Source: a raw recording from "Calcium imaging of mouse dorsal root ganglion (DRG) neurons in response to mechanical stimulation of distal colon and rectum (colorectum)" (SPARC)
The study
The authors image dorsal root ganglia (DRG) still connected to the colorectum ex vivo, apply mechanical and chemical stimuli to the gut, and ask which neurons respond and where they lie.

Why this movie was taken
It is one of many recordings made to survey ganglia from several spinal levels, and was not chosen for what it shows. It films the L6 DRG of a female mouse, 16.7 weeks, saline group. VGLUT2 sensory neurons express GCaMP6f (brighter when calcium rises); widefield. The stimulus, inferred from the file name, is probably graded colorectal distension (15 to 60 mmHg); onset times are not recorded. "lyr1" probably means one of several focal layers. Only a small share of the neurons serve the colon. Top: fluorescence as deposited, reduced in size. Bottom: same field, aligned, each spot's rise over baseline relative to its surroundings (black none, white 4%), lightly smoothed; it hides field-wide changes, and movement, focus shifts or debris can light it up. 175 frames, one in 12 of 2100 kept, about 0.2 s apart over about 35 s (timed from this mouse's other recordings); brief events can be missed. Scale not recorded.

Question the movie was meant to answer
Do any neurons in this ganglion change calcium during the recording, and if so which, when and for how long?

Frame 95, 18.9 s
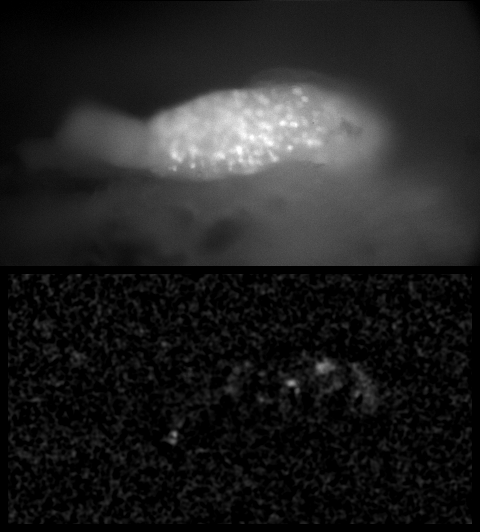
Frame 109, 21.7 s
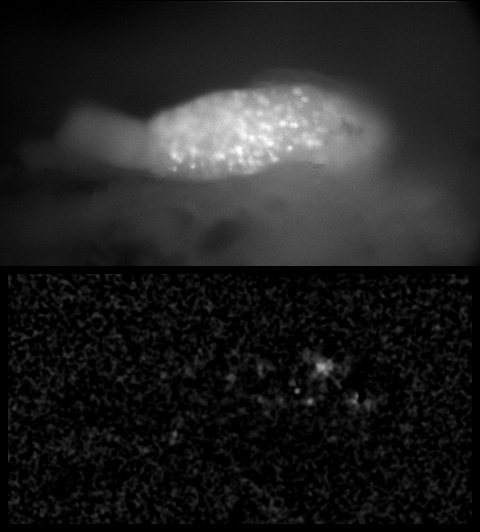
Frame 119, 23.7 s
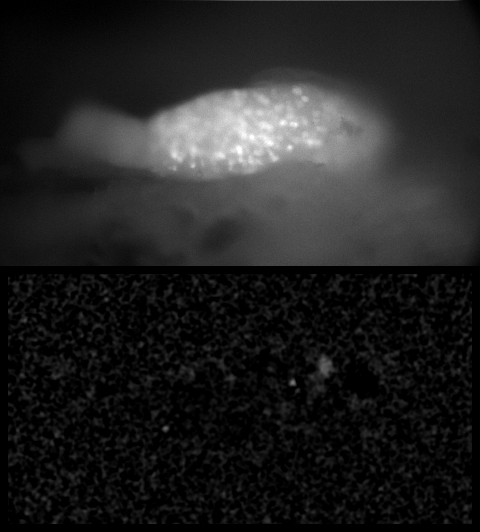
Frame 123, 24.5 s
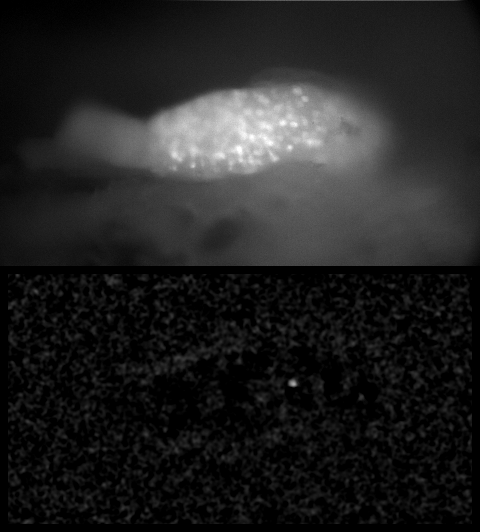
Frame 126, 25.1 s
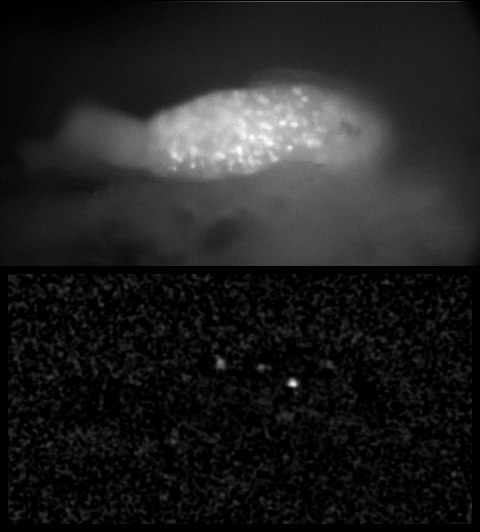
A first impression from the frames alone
One edge soma is recruited only at later tissue shifts and adapts within 2-3 s while the shift is held. Seen: this soma is silent at the first two shifts. It gains about 4% at the third and about 8% at the fourth, where 7% of the rise comes within 0.2 s. It is half down about 1 s after its peak and near baseline by 28 s, while the ganglion stays displaced to about 30 s. Established: a spike volley opens somatic calcium channels, and GCaMP6f fades once spiking slows. Inference: if the shifts mark rising pressure steps, this is a high-threshold, rapidly adapting colorectal afferent. The held position makes movement a poor explanation for the fade.

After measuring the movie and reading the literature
One gut-linked neuron answers stretch only briefly
One nerve cell at the edge of a mouse sensory ganglion lit up only briefly in four of the five stretch steps it clearly answered, although the tissue seemed to stay displaced, while in one of three fluid-flow recordings it stayed lit for about six seconds.

What could not be tested comes first. This file has no pressure log, no full-rate frames and no proof that the cell serves the colon, and no other mouse was examined. Two tests went against the first reading: the third-shift response does not adapt, and another focal layer shows the cell answering earlier than the third step.

What is seen: at the fourth shift one soma on the lower edge of this L6 ganglion climbs about 6% in one 0.2 s sample, peaks at 6-8%, halves in 0.8 s and is near baseline by about 28 s, while the ganglion stays displaced to about 30 s. Edge controls stay flat and the trace survives motion regressors. However, vertical displacement partly relaxes during that hold, and the spot was chosen from this event. The third-shift rise, 3-4%, is shared by a neighbour and climbs again late in the step.

The independent test is layer 2. There the same spot gives 4-6% transients of 0.8-1.6 s at steps two, three and four, and none at step one. Displacement is held steadily, and a one-frame sideways jolt has no effect. Counting both resolved layers, 4 of 5 responses in 8 steps are brief. Out-of-focus layer 0 gives 0 of 4. Selected responding positions in layer 2 mostly hold plateaus (13 of 15 values at steps 2-4 have late/peak of at least 0.46) and respond at step one. So neither the indicator nor the stimulus simply faded. Some other cells do fade at certain steps, so fading is not unique to this one.

In one of three shear-labelled movies (layer 2) the soma rises 9-14%, depending on method, for about 6 s, declining on the way. Layer 1 shows nothing, although little moved there. The cell can therefore stay active for seconds, and 'rapidly adapting' describes only its distension responses.

Inference: if the shifts are the published 5 s steps of 15 to 60 mmHg, this is an afferent with a threshold above the lowest step, firing perhaps one or a few spikes at onset (published single-spike width 1.31 s). Adaptation of the nerve ending, gut-wall relaxation and pressure during flow are not separated. Widefield overlap of two cells is possible but not favoured, since distension and shear centroids agree within about 0.5 px.

The nearest paper opened, PMC6513768, classifies 791 such cells by threshold and shear. Rapidly adapting, high-threshold colonic afferents are known, mainly mesenteric splanchnic ones. What is left as new is the time course of one cell: a new case of a known kind.

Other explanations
1. Movement or focus artefact: about 5-10% for main step 4 and the lyr2 transients, about 50% for much of main step 3.
For: events begin at tissue shifts; the spot is on a steep brightness edge; dy partly relaxes during main step 4; the neighbour rises at step 3.
Against: lyr2 displacement is held while the signal fades; there is no matching event at releases; a one-frame 0.58 px sideways jolt in lyr2 (frame 144) gives 0.6 then -0.8%; the lyr2 neighbour is flat and the shape is a blob, not a dipole. The jolt tests lateral movement only; a brief focus change was not measured directly.

2. Indicator or field-wide effect: under 5%. Local-ring subtraction was used and other positions show plateaus at the same time.

3. Gut-wall mechanics (stress relaxation, contraction, moving receptive field) making the local stimulus brief: about 25%, and it can coexist with the main reading. Local strain is not measured. A few other cells also fade.

4. Two overlapping somata, one distension- and one shear-driven: about 10%. Widefield cannot exclude it. Against: the lyr2 distension and shear centroids are about 0.5 px apart, with areas of 31 and 26 px.

5. Non-colonic afferent driven by tissue movement: about 7%. The described preparation has the colorectum attached.

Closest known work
Nearest: PMC6513768 (opened). Same preparation and stimuli, 791 cells, classes by threshold and shear (18.2% HT-muscular and 18.4% muscular-mucosal in L6), few spikes at threshold. Left as new: only the time course of one soma, brief to distension (4 of 5 responding steps) and longer in one shear movie. The passages read do not analyse held-step adaptation.

PMC7991386 (opened): same group and method; its stated classes have no place for a cell silent at 15 mmHg, responsive from 30 mmHg and to shear.

PMC6288476 (opened): a review. Rapidly adapting, noxious-threshold responses are known for splanchnic mesenteric afferents, not identified in the pelvic nerve. Pelvic muscular afferents adapt more slowly than splanchnic ones. Muscular-mucosal afferents are pelvic with low thresholds.

PMC3791392 (opened): maintained stretch gives maintained discharge in rectal afferent endings; different time course.

PMC10501318 (opened): in vivo S1 DRG GCaMP6f responses to colon brush and balloon; no such stepwise comparison in the passages read.

PMC10105732 (opened): nothing comparable in the passages read.

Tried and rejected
- Motion: tested by subpixel registration, aligned versus unaligned traces, edge controls and a template fit with gradient and Laplacian regressors; sharpness was plotted beside it. Judged unlikely for step 4 and lyr2; a serious doubt for step 3. Registration at main step 3 flips between about -0.25 and +0.05 px, so that step is the least reliable.
- Recruitment only from the third shift: rejected as a fixed threshold (lyr2 step 2 gives 6%).
- Amplitude growing with step: not reproduced in lyr2 (6.9, 4.7, 4.9% above pre-step).
- lyr0 shear: not counted, because of dipoles and blur.
- lyr1 shear: negative, but weak, as little moved and few cells responded.
- Projection, averaging and excerpting: widefield can merge somata. One-in-12 sampling and 8-bit reduced video cannot create a transient lasting several samples, but can hide spikes and blur the rise time. My traces come from the raw panel, not the processed panel.
- Other mice were not opened: the five-movie limit was used on this ganglion, so generality is untested.
- Ten literature searches gave no matched single-cell report.
- My first report overstated the fade as specific to this cell and the centroid match with the main movie; both are corrected here.

